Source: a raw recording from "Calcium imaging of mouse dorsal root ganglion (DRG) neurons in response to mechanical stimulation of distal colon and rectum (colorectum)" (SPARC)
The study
The collection was made to characterize how sensory neurons serving the distal colon and rectum respond to mechanical and chemical stimuli, and where they lie in thoracolumbar and lumbosacral dorsal root ganglia (DRGs). Colorectum, spinal nerves and DRGs were removed together and kept in 32–34°C Krebs solution.

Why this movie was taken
It is one recording of many, not chosen for its content: L1 DRG, male mouse, 20.1 weeks, saline group. The stimulus, inferred from the file name, is probably graded colorectal distension (15 to 60 mmHg); onset times are not recorded. VGLUT2 neurons express GCaMP6f (brighter when calcium rises); only a small share of a ganglion's neurons serve the colon. Widefield. Top: fluorescence as deposited, reduced in size. Bottom: same field, aligned, each spot's rise over baseline relative to its surroundings (black none, white 4%), lightly smoothed; it hides field-wide changes, and focus shifts, movement or debris can light it up. Rings or crescents when tissue shifts are probably dust. 178 frames over about 32 s (timed from this mouse's other recordings), one kept in 18 of 3200, so brief events can be missed. Scale unknown.

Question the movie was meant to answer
Do any neurons in this ganglion change their calcium signal during the recording, and if so, where and when?

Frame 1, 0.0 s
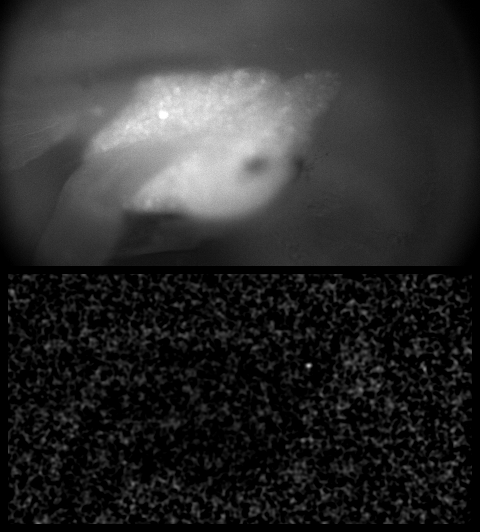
The L1 dorsal root ganglion houses the cell bodies of sensory neurons, each sending one axon branch to the periphery and another toward the spinal cord. The few that serve the colorectum reach it through sympathetic-side (splanchnic) nerves. In such neurons, stretch of the gut wall opens mechanosensitive channels in the endings. If spikes travel back and invade the soma, voltage-gated calcium channels open and GCaMP6f brightens within a fraction of a second, then fades as calcium is cleared. Probable graded distension would test which somata respond, and at what pressure.

At this moment most of the ganglion looks quiet. Packed round somata give its upper part and tapering far end a grainy texture, while smoother tissue, probably axon bundles and out-of-focus cells, lies between and below. One soma far outshines its neighbours yet shows no rise over baseline, so its brightness probably reflects strong GCaMP expression or a persistently high calcium load, perhaps from injury, rather than a new response.

The exception is a single compact, roughly cell-sized spot near the tapering end, already above baseline. It may be a neuron that fired spontaneously or just before filming. With stimulus onset unknown, one frame cannot tie it to the colon, and its time course must show whether it behaves like a calcium transient.

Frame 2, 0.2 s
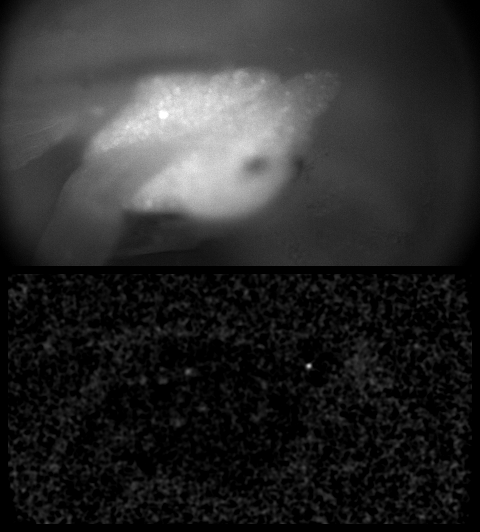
The neuron near the tapering end is still holding its calcium signal above baseline. Its compact spot keeps its place and is at least as strong as before, so it is not one-frame noise. Either calcium is still entering with continued spiking, or the soma is clearing an earlier load slowly. In this kind of preparation a somatic GCaMP6f transient usually takes one to two seconds to return to baseline (PMC6513768), longer than this interval, so the two cannot yet be separated.

In the upper, soma-packed part, a second cell-sized spot is now faintly above baseline, with weaker ones around it, including near the very bright soma. These could be small calcium rises in a few neurons. However, the somata also look slightly crisper, and a small focus shift would raise several bright cells together, so I would not call them responses unless they grow or persist. Nothing suggests a broad recruitment of neurons, and most of the ganglion stays quiet.

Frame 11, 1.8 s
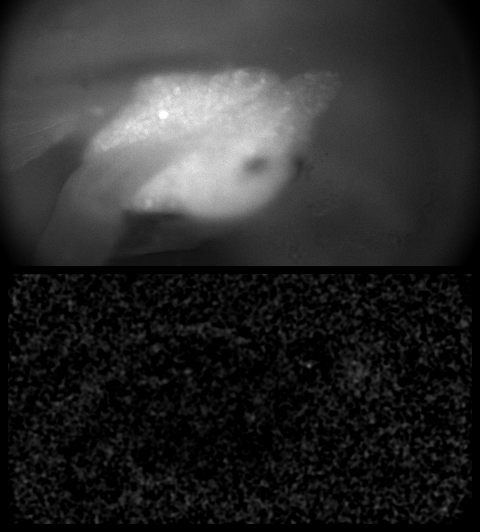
The neuron near the tapering end is now partly clearing its calcium. Its spot stays strong until about 0.4 s, then falls in place to roughly half by 1.6–1.8 s, with no clear second rise. This decline in a single fixed soma fits the tail of a calcium transient, since somatic GCaMP6f in such preparations recovers within one to two seconds of a spike (PMC6513768). Spiking has probably slowed, leaving pumps and exchangers in the plasma membrane and ER, together with mitochondrial uptake, to lower the load while GCaMP6f releases its calcium. The remaining half means the cell is not yet at rest. The rise came before or at the start of filming, so its trigger is unknown, and spontaneous firing is as plausible as colonic stretch.

The fainter spot among the upper somata is strongest at 0.2–0.7 s and then weakens. Another small spot, near the upper margin toward the tapering end, is up only from about 0.7 to 1.1 s. Either could be a small transient, but the somata also look slightly softer by 1.8 s, so a focus drift remains possible. No other neuron is convincingly recruited. The diffuse haze beyond the tapering end lies outside the ganglion and is not a soma signal.

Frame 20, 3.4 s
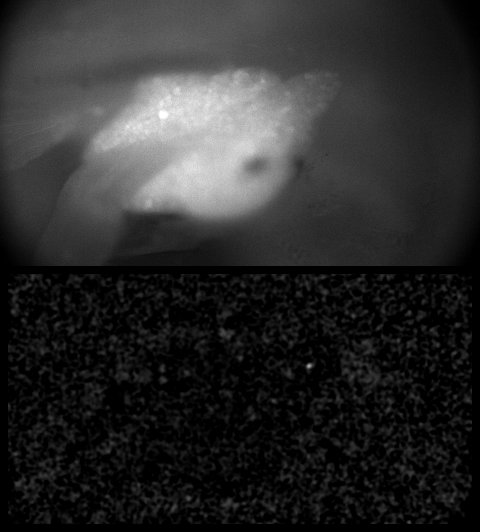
The neuron near the tapering end has loaded calcium again, so the earlier fade was a pause rather than the end of its activity. Its spot climbs from about half its first level at 1.8 s to nearly that level at 2.4–2.5 s, dims partly by 2.9–3.3 s, then edges up at 3.4 s. The first climb is the firmer event, because no other soma brightens strongly with it, which argues against a focus shift. A few spikes invading the soma, each opening voltage-gated calcium channels before the last load is cleared, would probably give this rise and incomplete recovery. Ongoing irregular firing fits, whether spontaneous or driven by a peripheral ending; nothing yet links it to colonic stretch.

By 3.3–3.4 s a few upper somata, some near the very bright one, rise faintly together. The tissue also looks slightly crisper, so focus may explain these, and perhaps part of the latest upturn. Most neurons remain quiet.

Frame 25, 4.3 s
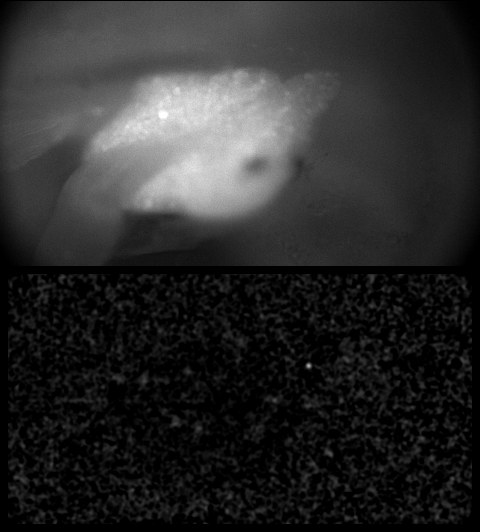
The neuron near the tapering end is holding a renewed calcium load. Its soma strengthens from 3.4 to about 3.6–3.8 s, then eases only about a seventh through 4.3 s. After the first event this cell lost over a third of its signal in a similar time, so calcium is probably still entering and nearly balancing removal. Repeated spikes reaching the soma, too closely spaced for GCaMP6f to resolve one by one, would probably do this; release from internal stores is possible but less needed.

The upper somata that rose faintly at 3.4 s, including those near the very bright one, sink back by 3.8 s while this neuron stays up. That separation makes focus an unlikely cause of its upturn, which I had left open, and weakens the case for recruitment among the upper cells. Deeper in the ganglion body, near the base of the tapering end, one small site begins to rise above background by 4.3 s; it could be another neuron starting to load, but it is still weak. Clear activity rests on one cell, which fits spontaneous firing or a single stimulated afferent.

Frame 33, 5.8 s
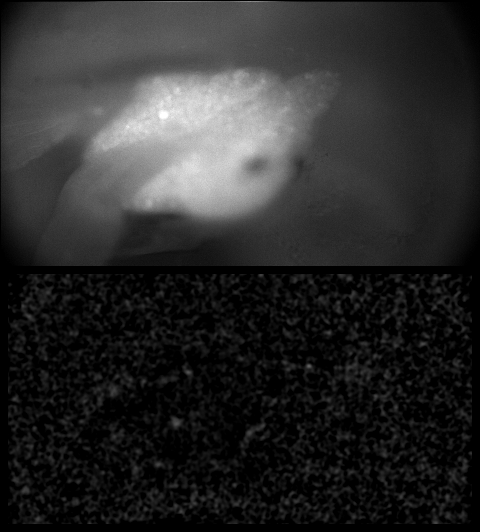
The neuron near the tapering end is now clearing calcium faster than it enters, so the plateau has ended. Its compact spot declines unevenly from about 4.5 s to roughly half its peak by 5.8 s, with no clear new rise. Spikes probably became sparser or stopped, letting pumps, exchangers and mitochondria catch up. A third rise and fall in one fixed soma supports intermittent firing, though no stimulus can be tied to it.

The site near the base of the tapering end is strongest from about 4.5 to 5.1 s and fades by 5.8 s, a small transient that could be another neuron out of step with the first. From about 5.2 s a broad, faint signal also appears at the opposite end of the soma-packed tissue and persists to 5.8 s, perhaps a further neuron beginning to load.

A broader patch in the smooth lower tissue grows by 5.6 s and persists; a deep, out-of-focus soma is possible. However, by 5.8 s a crescent at the dark spot and a streak along the ganglion's edge suggest slight tissue movement, so that patch remains uncertain.

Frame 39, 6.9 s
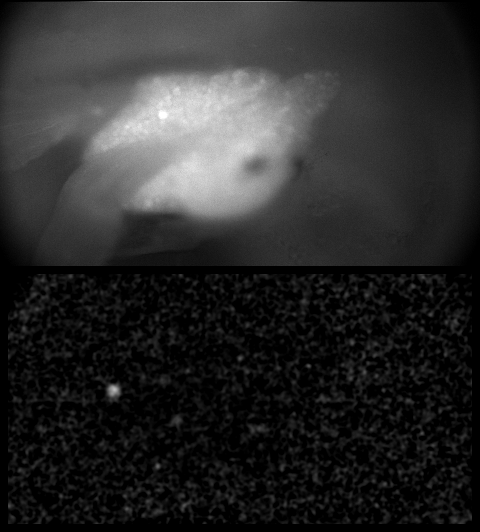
A second neuron has now become active, at the opposite end of the soma-packed tissue from the first, beyond the very bright soma. Its calcium, faintly raised since about 5.2 s, climbs steeply from 5.8 to 6.3 s and is still edging up at 6.9 s. This is the clearest response so far: one compact, fixed soma rises while the tissue around it stays dark, so focus or movement is an unlikely cause. A single spike lifts GCaMP6f almost at once, so a climb of more than a second probably reflects a train whose transients add together, as they do above about 0.5 spikes per second in such ganglia (PMC6513768). The spot is about twice as wide as the first neuron's, perhaps because the cell is larger or deeper.

The first neuron keeps fading and does not join in. Separate firing patterns argue against one shared drive, although colonic afferents with different thresholds could also differ in timing.

A small site at the lower edge has also risen since about 5.5 s. It could be another neuron, but it rises as the tissue softens slightly, so focus may contribute. The patch in the smooth lower tissue weakens, so its identity stays uncertain.

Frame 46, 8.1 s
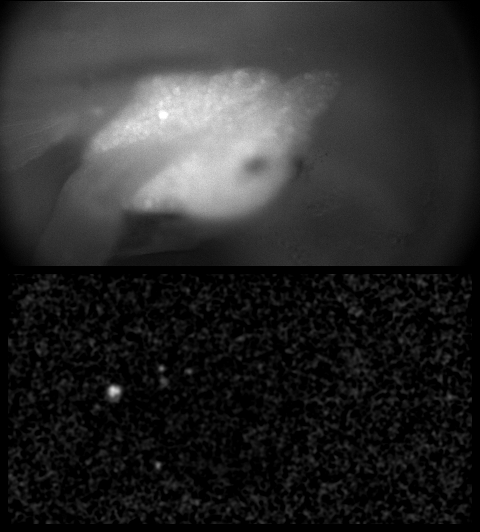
The second neuron is still gaining calcium. Its soma brightens gradually from 6.9 s, mostly by about 7.6 s, and stays near that level through 8.1 s. Having now stayed up for well over a second, it probably keeps firing spikes that invade the soma, with voltage-gated entry outpacing or matching pumps, exchangers and mitochondrial uptake. Its core looks uneven, perhaps because the nucleus holds less GCaMP6f or because an adjacent cell overlaps in depth.

The first neuron is indistinguishable from its surroundings by about 7.6 s, so its fall overlapped the second's rise by a second or two but the two did not share an onset. Any stimulus driving the second remains unidentified.

From about 7.2 s a small soma immediately beside the very bright one strengthens to a compact spot at 8.1 s, with weaker signals at the bright soma and further out. The tissue does not sharpen with it, so a small transient from a few spikes is more likely than refocusing, though the cluster calls for caution. The lower-edge site also grows, to the strongest after the second neuron, and could be another active cell. The patch at the dark spot disappears by 8.0 s, and is more likely movement than neuronal calcium.

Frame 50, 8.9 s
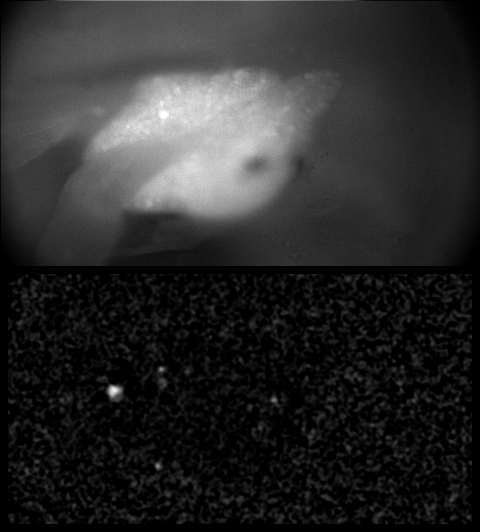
The second neuron is holding its calcium near its peak. Its soma stays bright from 8.1 to 8.9 s, still creeping upward. After more than two seconds with no fading, calcium entry probably still matches or slightly exceeds removal, as sustained spiking would produce. Slow clearance alone should have shown some decline, although GCaMP6f cannot reveal the spike rate here. The two-part core has merged into a more continuous peak, so the earlier unevenness is weak evidence for a nucleus or a second cell.

The site in the ganglion body near the base of the tapering end, which rose briefly at 4.5–5.1 s, rises again between 8.5 and 8.7 s and persists at 8.9 s. Returning to exactly the same place favours one soma firing intermittently, so it is a candidate third neuron. The outlying spot near the very bright soma fades, while the small soma beside the bright one and the lower-edge site hold. Their unequal changes argue against a purely shared focus shift without proving spiking. Most of the ganglion remains quiet.

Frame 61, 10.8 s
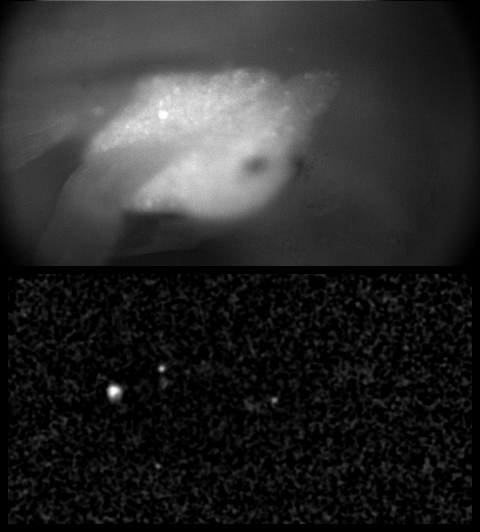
The second neuron is still slowly gaining calcium more than five seconds after its rise began. Its soma ends this stretch about 15% stronger, and rounder, by 10.8 s, with no sign of recovery. The first neuron lost half its calcium within little more than a second when its input lapsed, so a climb this long probably means continued spiking, with entry just ahead of removal. Slow calcium release from stores, or sustained entry in an injured cell, would look similar.

The site near the base of the tapering end now looks more like a third active neuron. It peaks at about 9.4–9.6 s, then eases but persists to 10.8 s in one place; a broad, faint patch appears beside it at the end. A few spikes could produce this small rise.

The small soma beside the very bright one surges between about 10.3 and 10.8 s to become the strongest site after the second neuron, while the bright soma itself does not follow. That separation favours a real transient, probably a short run of spikes on top of its earlier rise. The lower-edge site waxes and wanes on its own schedule. Several cells are therefore probably active at once, but their onsets are staggered and mark no stimulus.

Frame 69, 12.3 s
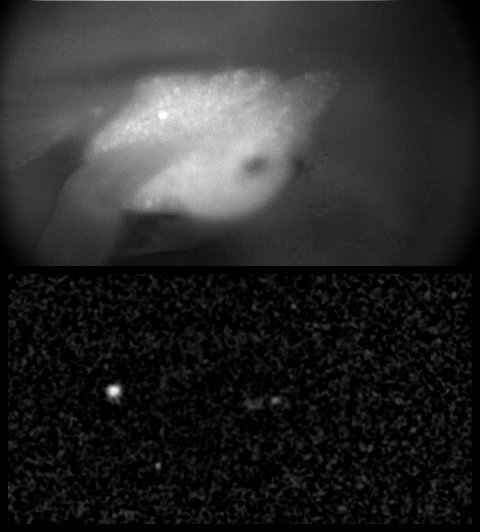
The second neuron keeps a high calcium load, now about seven seconds after its rise began. Its soma stays bright throughout, with a slightly smaller, less intense core by 12.3 s. That easing is too slight to call recovery, so entry probably still nearly matches removal, most simply through continued spiking, though slow store release or injury-related entry remains possible.

The possible third neuron, near the base of the tapering end, also stays active, dipping and then recovering by 12.3 s. Beside it, deeper in the ganglion body, a patch strengthens to about 11.8 s, then spreads and dims. A second, deeper cell could be active there, but local tissue or focus movement could light up both.

The small soma beside the very bright one sinks from its peak at 10.8 s to near background by 12.3 s, losing most of it after 11.8 s. The second neuron, the third site and the lower-edge site all stay up meanwhile, so this is probably true clearance after its spikes stopped rather than a focus drift. The first neuron remains quiet.

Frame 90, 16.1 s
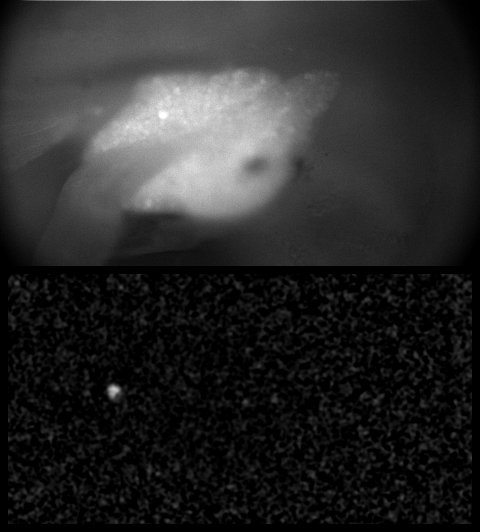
The second neuron is now slowly losing calcium, about eleven seconds after its rise began. Its soma holds near its peak to about 13.6 s and within a tenth of it to about 15.0 s, then dims to 16.1 s, still well above its surroundings. The first neuron lost half its signal within little more than a second, so this shallow decline probably means spikes are still arriving, but less often, with removal slightly ahead of entry. Alternatively, firing has stopped and mitochondria, having buffered a large load, are releasing it slowly and prolonging the tail; GCaMP6f alone cannot tell these apart.

The other sites fade at different rates. The deep patch is lost by about 13.9 s and the lower-edge site nearly so by 14.6 s, ending about nine seconds of wavering signal, while the possible third neuron, near the base of the tapering end, declines slowly and is still weakly raised at 16.1 s. Staggered endings are easier to explain by small transients in separate cells than by one shared focus shift. Only faint, brief spots appear elsewhere. The first neuron stays quiet, leaving one clearly active soma.

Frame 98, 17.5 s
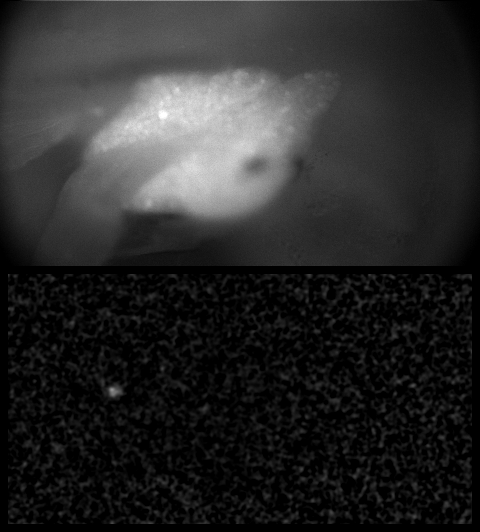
The second neuron is now clearing its calcium more decisively, with removal outpacing entry. Its soma dims steadily in place from 16.1 to 17.5 s, losing roughly a third of its remaining signal without a visible upturn, somewhat faster than over the preceding seconds. Spiking has probably become sparse or stopped, leaving plasma-membrane and ER pumps and exchangers to lower the load. The tail is still slower than the first neuron's, which would fit mitochondria returning calcium taken up during a long discharge, a larger soma, or a few residual spikes. The fading is uneven across the soma, but a deep, blurred cell gives no reliable subcellular detail.

The signal at the possible third neuron, near the base of the tapering end, lingers to about 16.8 s and then sinks toward background, closing a slow decline from a peak several seconds earlier. That course suits a small, drawn-out transient in one soma, though its weakness leaves some doubt. The first neuron remains quiet and no new soma is clearly recruited, so activity is winding down.

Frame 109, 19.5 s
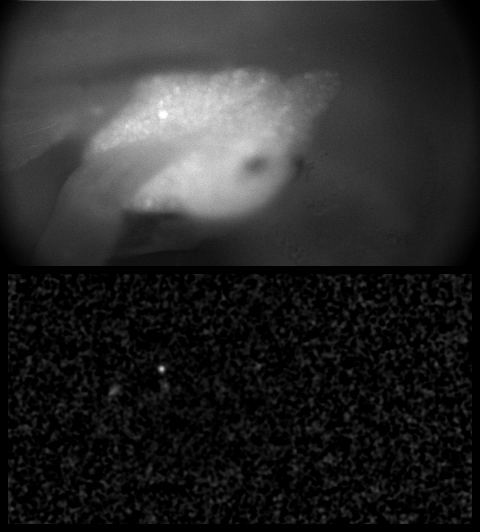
The small soma immediately beside the very bright one is gaining calcium again while the second neuron clears its load. Its signal, at most faint before 17.5 s, strengthens mostly by 18.6 s and stays up to become the field's strongest at 19.5 s. It occupies the same place as the rise of about 7–12 s, so one cell has probably been active twice, several seconds apart. A compact rise over about a second would fit a train of spikes opening voltage-gated calcium channels in the soma and adding together. A weaker patch also appears at the far edge of the very bright soma, and the tissue shifts slightly by 19.2 s, so movement may contribute there; the sharp, fixed spot is harder to explain that way.

The second neuron dims steadily to less than a third of its peak, about fourteen seconds after becoming active. The two overlapped earlier and now move in opposite directions, which argues against a shared drive, and firing in the second has probably stopped. The first neuron stays quiet.

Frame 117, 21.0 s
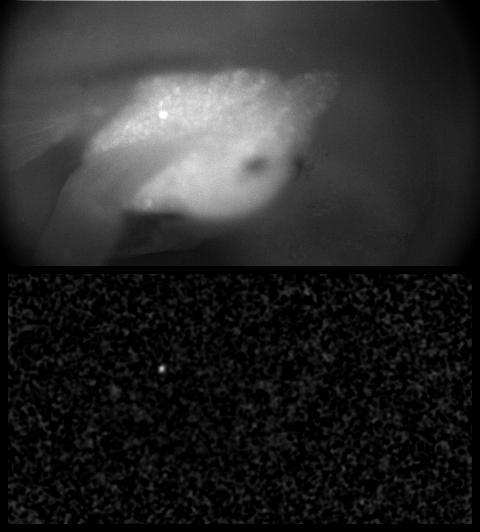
The small soma beside the very bright one is holding its calcium load, now about three seconds after this second rise began. Its spot stays compact, fixed and close to its 19.5 s level through 21.0 s, so entry probably still roughly balances removal, as repeated spikes invading the soma would produce; a slowly cleared load is possible. The weak patch at the very bright soma sinks into the background by about 20.1 s while this cell stays up, which makes a shared focus shift less likely and strengthens the case for a real response.

The second neuron has nearly finished recovering: its remnant wavers and is only a trace at 21.0 s, with no renewed rise.

Among the upper somata toward the tapering end, a tiny spot is up from about 18.8 s, strongest at 20.1 s, and gone by 20.8 s. A similar faint spot stood in the same place at about 12.5–13.6 s. One or a few spikes in another neuron could do this, and the repeat makes noise less likely, but it is too weak to confirm. Activity again rests mainly on one cell.

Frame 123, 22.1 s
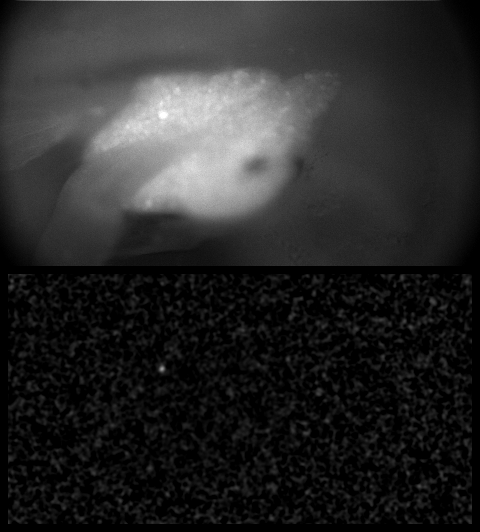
The small soma beside the very bright one is now lowering its calcium, so the balance between entry and removal has tipped toward removal. Its spot stays strong to about 21.3 s, then weakens in place to a clearly dimmer but distinct signal by 21.7–22.1 s, with no renewed rise. After about three seconds of holding, spikes have probably become sparser or stopped, leaving pumps, exchangers and mitochondria to draw the load down. A slight focus change could contribute to the dimming of so small a spot.

The second neuron's last trace is gone from about 21.5 s, completing a recovery of several seconds.

Where the upper somata meet the tapering end, a faint compact spot builds from about 20.4 s, is clear by 21.3 s and persists, wavering, to 22.1 s. It sits on a soma visible in the tissue, apart from the deeper third site. Repeating in one place makes noise less likely, and a few spikes in one neuron could cause it, but it is weak. The rest of the ganglion stays quiet.

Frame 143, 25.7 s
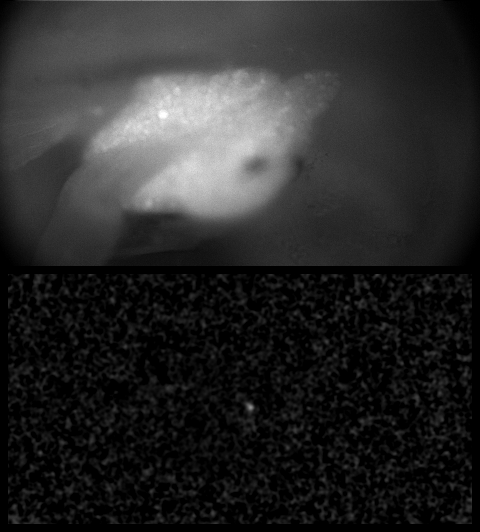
A site in the ganglion body, between the soma-packed tissue and the dark spot, is now gaining calcium. It emerges faintly from about 24.1 s, then climbs steeply after 25.3 s to a compact, much stronger spot at 25.7 s. It lies within the deep patch that rose briefly at about 11–12 s, so the same soma may have been active then. A slow start and steep local climb would fit spikes arriving sparsely, then faster, with their calcium adding up. Because movement has produced signal at the dark spot before, its later decay must test this reading.

A second small site close by, toward the very bright soma, is faintly up from about 23.9 to 25.0 s and then fades as its neighbour climbs, so the two are probably separate cells.

The small soma beside the very bright one weakens further at 22.6 s and is indistinguishable by 23.3 s, so removal has finished outpacing entry. It clears faster than the second neuron did, probably because its load was smaller.

The faint soma where the upper tissue meets the tapering end stays up to about 24.4 s, a weak transient lasting some four seconds, and is gone by 25.1 s. No common onset marks a stimulus.

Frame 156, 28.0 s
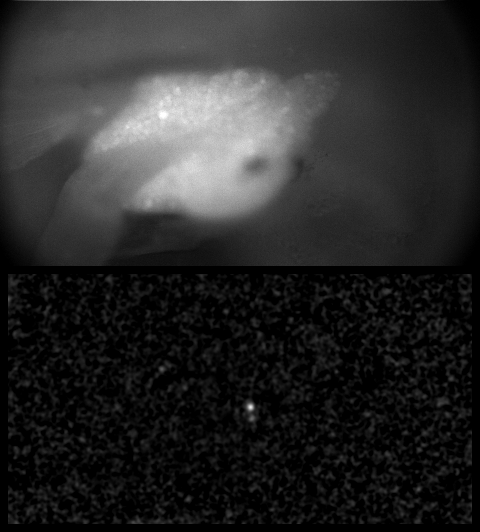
The neuron in the ganglion body near the dark spot keeps gaining calcium and then holds it. Its soma climbs from 25.7 s, mostly by about 26.4–26.8 s, and stays strong and compact in one place through 28.0 s. With no fading for over a second after the steep rise, calcium entry through voltage-gated channels probably still matches removal, as repeated spikes would produce; slow clearance after a brief burst cannot yet be excluded. Its steadiness makes a neuronal response more likely than movement, although it has not yet decayed.

From about 27.3 s a weaker spot emerges beside it, toward the dark spot, and is distinct by 27.7–28.0 s. This could be an adjacent soma joining later or part of the same cell, but its closeness to the dark spot leaves slight movement possible.

The small soma beside the very bright one shows a brief, weak third rise at about 27.8–28.0 s, less than half its last, perhaps one or a few spikes. The first and second neurons stay quiet, so firing again rests mainly on one cell.

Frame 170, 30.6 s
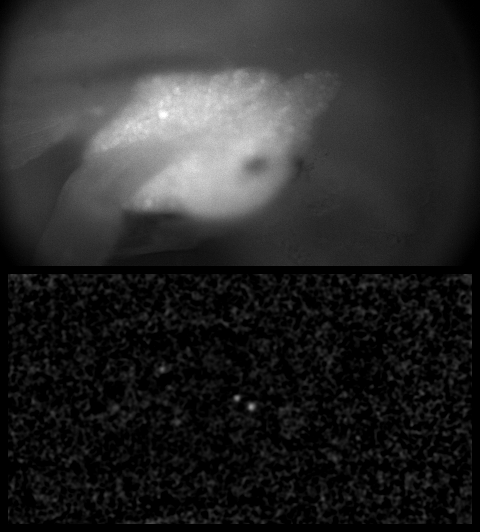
The neuron in the ganglion body near the dark spot is now slowly clearing its calcium. Its soma stays near peak to about 28.9 s, then dims in place, mostly by 30.0 s, but remains well above its surroundings at 30.6 s. A steep rise, a hold of about two seconds and a gradual decline in one compact site supply the decay I was waiting for and favour a real transient over movement. Spikes have probably become sparser, letting extrusion and uptake edge ahead of entry.

The separate small soma close by, on the side toward the very bright one, loads calcium again, more strongly than at 24 s: a trace at 29.6 s becomes distinct by 30.2 s and slightly stronger by 30.6 s. Its rise while its neighbour falls argues against a shared shift, and a few spikes could explain it.

The weaker spot toward the dark spot is largely lost by 28.4 s and only flickers later, so I would no longer suggest a joining cell there. The small soma beside the very bright one fades by 28.5 s and returns weakly at 30.4–30.6 s, which would fit isolated spikes.

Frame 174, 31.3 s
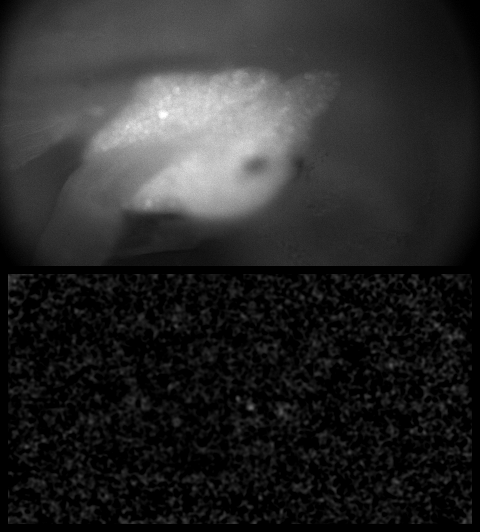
The two neighbouring neurons in the ganglion body are now both losing their calcium signal. The larger one holds to about 30.7 s, then dims in place to a little under half its peak by 31.3 s. The small soma beside it, which had only just loaded, starts to fade by about 30.9 s and has lost half its signal by 31.3 s. Spiking has probably stopped or thinned in both, leaving extrusion and uptake largely unopposed, and the small cell's brief signal would fit only a few spikes.

Their fall is nearly simultaneous, however, and the small soma beside the very bright one fades too. Over the same time a weak, diffuse patch strengthens near the ganglion's edge, beyond the dark spot, having begun faintly at about 30.2 s. A slight focus or tissue shift could therefore exaggerate the fading and feed that patch, so I would not call it a new neuron.

No other soma is convincingly recruited. Activity remains sparse and staggered, with no link to colonic stretch established.

